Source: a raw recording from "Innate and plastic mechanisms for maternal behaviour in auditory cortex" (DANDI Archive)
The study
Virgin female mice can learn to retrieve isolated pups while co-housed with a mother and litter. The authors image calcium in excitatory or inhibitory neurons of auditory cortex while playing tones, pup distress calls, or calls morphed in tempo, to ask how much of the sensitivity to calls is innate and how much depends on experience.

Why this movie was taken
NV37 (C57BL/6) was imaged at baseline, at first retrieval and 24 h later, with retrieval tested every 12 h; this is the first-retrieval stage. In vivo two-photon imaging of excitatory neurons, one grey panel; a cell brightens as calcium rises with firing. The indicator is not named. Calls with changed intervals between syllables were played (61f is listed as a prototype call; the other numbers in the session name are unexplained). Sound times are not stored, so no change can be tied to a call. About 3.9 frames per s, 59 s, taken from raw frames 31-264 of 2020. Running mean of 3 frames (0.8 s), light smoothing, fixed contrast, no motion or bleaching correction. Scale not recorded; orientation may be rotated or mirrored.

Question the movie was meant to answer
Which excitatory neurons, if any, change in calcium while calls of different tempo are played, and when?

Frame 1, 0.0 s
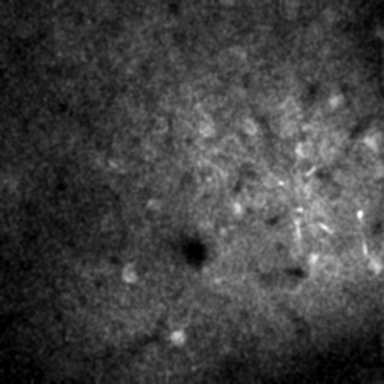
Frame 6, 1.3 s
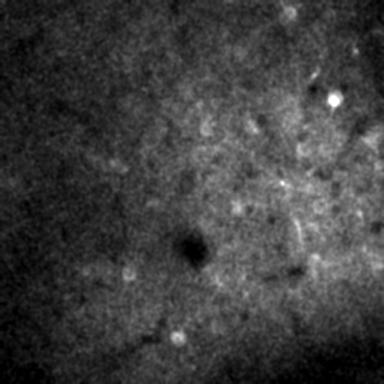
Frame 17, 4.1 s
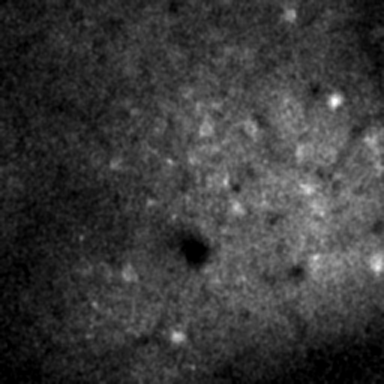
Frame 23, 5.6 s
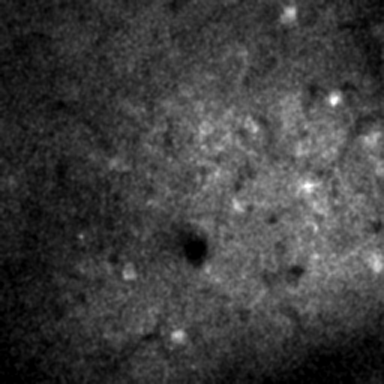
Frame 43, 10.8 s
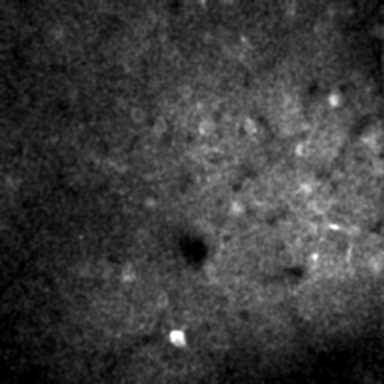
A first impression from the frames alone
The same spot and diagonal streak light together at the start and again about 52 s later. At 0.0 s a small spot and a short diagonal streak are lit below the central cells. At 52.2 s a spot and streak with matching spacing, angle and place relative to neighbouring cells are lit again, and both are weak or absent in the sampled frames between. In the opening frames this pair has faded by 1.3 s, while another spot and a vertical thread nearby stay lit, so the pair also separates from its neighbours by kinetics. My notes treated the 52 s streak as new. Inference: the two pieces belong to one neurite weaving through the plane, or to two fibres with a repeatedly shared drive. The second edge neuron is bright at 52.2 s but not at 0.0 s, so it is not an obvious parent. If the recurrence holds over the full recording, it could identify a reproducible input.

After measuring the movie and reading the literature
A spot and streak always light together
A small bright spot and a nearby short streak in a mouse's auditory cortex lit up together in both of their events in this movie and in five of six spot events in a second recording of the same tissue, most likely because both are pieces of one branching nerve-cell process crossing the focal plane.

Two tests that would settle this could not be run: there is no z-stack to trace the process, and only 232 of 2020 frames are available. One test went against the favoured reading: no link between the two pieces is detectable in the main movie.

Fine processes flash in this recording as well as cell bodies. The first reader noticed that a spot and a diagonal streak lit at 0 s are lit again at 52 s. They are. Both return to within about 1 px of their first positions, against widths near 5 px. In this clip 2 of 2 events are joint, and neither piece exceeds 4 SD in between. The neighbouring vertical thread outlasts them at the start and does not return at 52 s; a pair at the right edge returns at 40-41 s instead. A focus shift would not choose so selectively, and a 0.8 s running mean could not place matching events 52 s apart.

Two events are thin evidence, and the first is cut off by the start of the clip. A second recording of the same mouse and field, rec_15980964, supplies the independent test. With the same masks, 5 of 6 spot events and 5 of 5 streak events are joint. The exception is a spot shoulder at frame 88 with a weaker streak signal. The correlation is 0.92, against a maximum of 0.37 for shifted traces and 0.65 for 1,498 displaced masks.

Anatomy suggests why. In rec_15980964 a thin process climbs from the spot to a fork, and a dimmer band joins spot to streak. The fork correlates with the pair in both recordings but is clearly lit in only one event of each. The best reading is one branching neurite, possibly a dendrite, bright where it lies in the focal plane (about 0.85). Two fibres with shared drive remain possible (about 0.12): a left-hand cell joins some events but not others. The parent cell was not found; the bright edge neuron and ring-shaped soma dissociate from the pair.

The one-neurite inference is therefore supported but not proven. The hope of a reproducible input is untested: the process may be a dendrite, and sound times are missing.

This is ordinary. Disconnected pieces of one process in a field are a recognised problem (PMC12121936), and branches of one neuron share nearly all calcium events (PMC6974354; PMC6821494). Only the example is new, from one mouse and one field. The source paper could not be opened. The practical lesson is to count such pieces as one unit.

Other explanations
1. Two separate fibres with shared drive (about 0.12). FOR: the left-hand cell at (84,268) joins some events (964 r 0.64, null max 0.46; main r 0.43, below its null max of 0.51), as does a small blob at (221,160) (r 0.69 and 0.41; null max 0.29 and 0.20). So some events are part of wider co-activity, and the missing bridge in the main movie allows two fibres. AGAINST: that cell fires at main frames 69-81 with the pair silent, and is silent at main frame 1 and at 964 frames 149 and 162 when the pair is active. It is also the nearest match among displaced masks (r 0.65 against 0.92). A visible process joins the two in 964.

2. Motion or focus shift (about 0.02). AGAINST: small shifts, selective neighbours, recurrence in a second recording.

3. Chance overlap or spread-out neuropil signal (about 0.01). AGAINST: shift nulls and displaced masks in both recordings.

4. A visible soma as parent. The right-edge cell was -1.5 to 0 SD at frames 1-5 and stays > 4 SD to frame 228. The ring-shaped soma near (307,190) is unlit at event 1, late at event 2, and r = -0.14 in 964; its main-movie r of 0.27 exceeds its null max of 0.21 because of the late overlap. Both disfavoured; parent unidentified.

5. A reproducible input: cannot be tested.

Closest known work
Nearest: PMC12121936 (opened). It states that axons and dendritic branches go in and out of the field so that one structure appears as disconnected regions far apart, and groups regions by activity correlation. Same situation; differs in tissue (hippocampal CA1 axons) and in being a method paper. Left as new: only this particular example.

PMC6974354 (opened): tuft branches of one layer 5 neuron in mouse V1 have mean r 0.92, and branch-specific events are < 3%. Differs: sparse labelling, reconstructed parents, visual cortex.

PMC6821494 (opened): most dendritic transients coincide with global events, mouse motor cortex; parent soma imaged.

PMC6664352 (opened): review of axonal and dendritic calcium signals; background only.

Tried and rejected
Drift or focus artefact: rejected.
Processing: a centred 3-frame mean smears time by under a second and cannot create matching places 52 s apart, nor joint events in a second recording; it does hide sub-second lags, so the interpolated half-rise times (204.19 and 204.21) are not evidence of exact simultaneity. Smoothing of 0.9 px is far below the 31 px separation. A single plane could well break one neurite into two pieces; that is the favoured reading. Excerpting cuts off the start of event 1. Ring subtraction does not create the correlation (r 0.89 and 0.95 without it).
Edge cell, ring-shaped soma and left-hand cell as parent: each dissociates from the pair.
Field-wide census of repeated pairs: found 2 pairs (null mean 0.34, max 3) but MISSED this one, because the spot was not picked up at frame 1; not sensitive enough to say how common such pairs are.
Bridge in the main movie: not detected.
Neighbouring second streak at (335,226): fires separately (r 0.07).

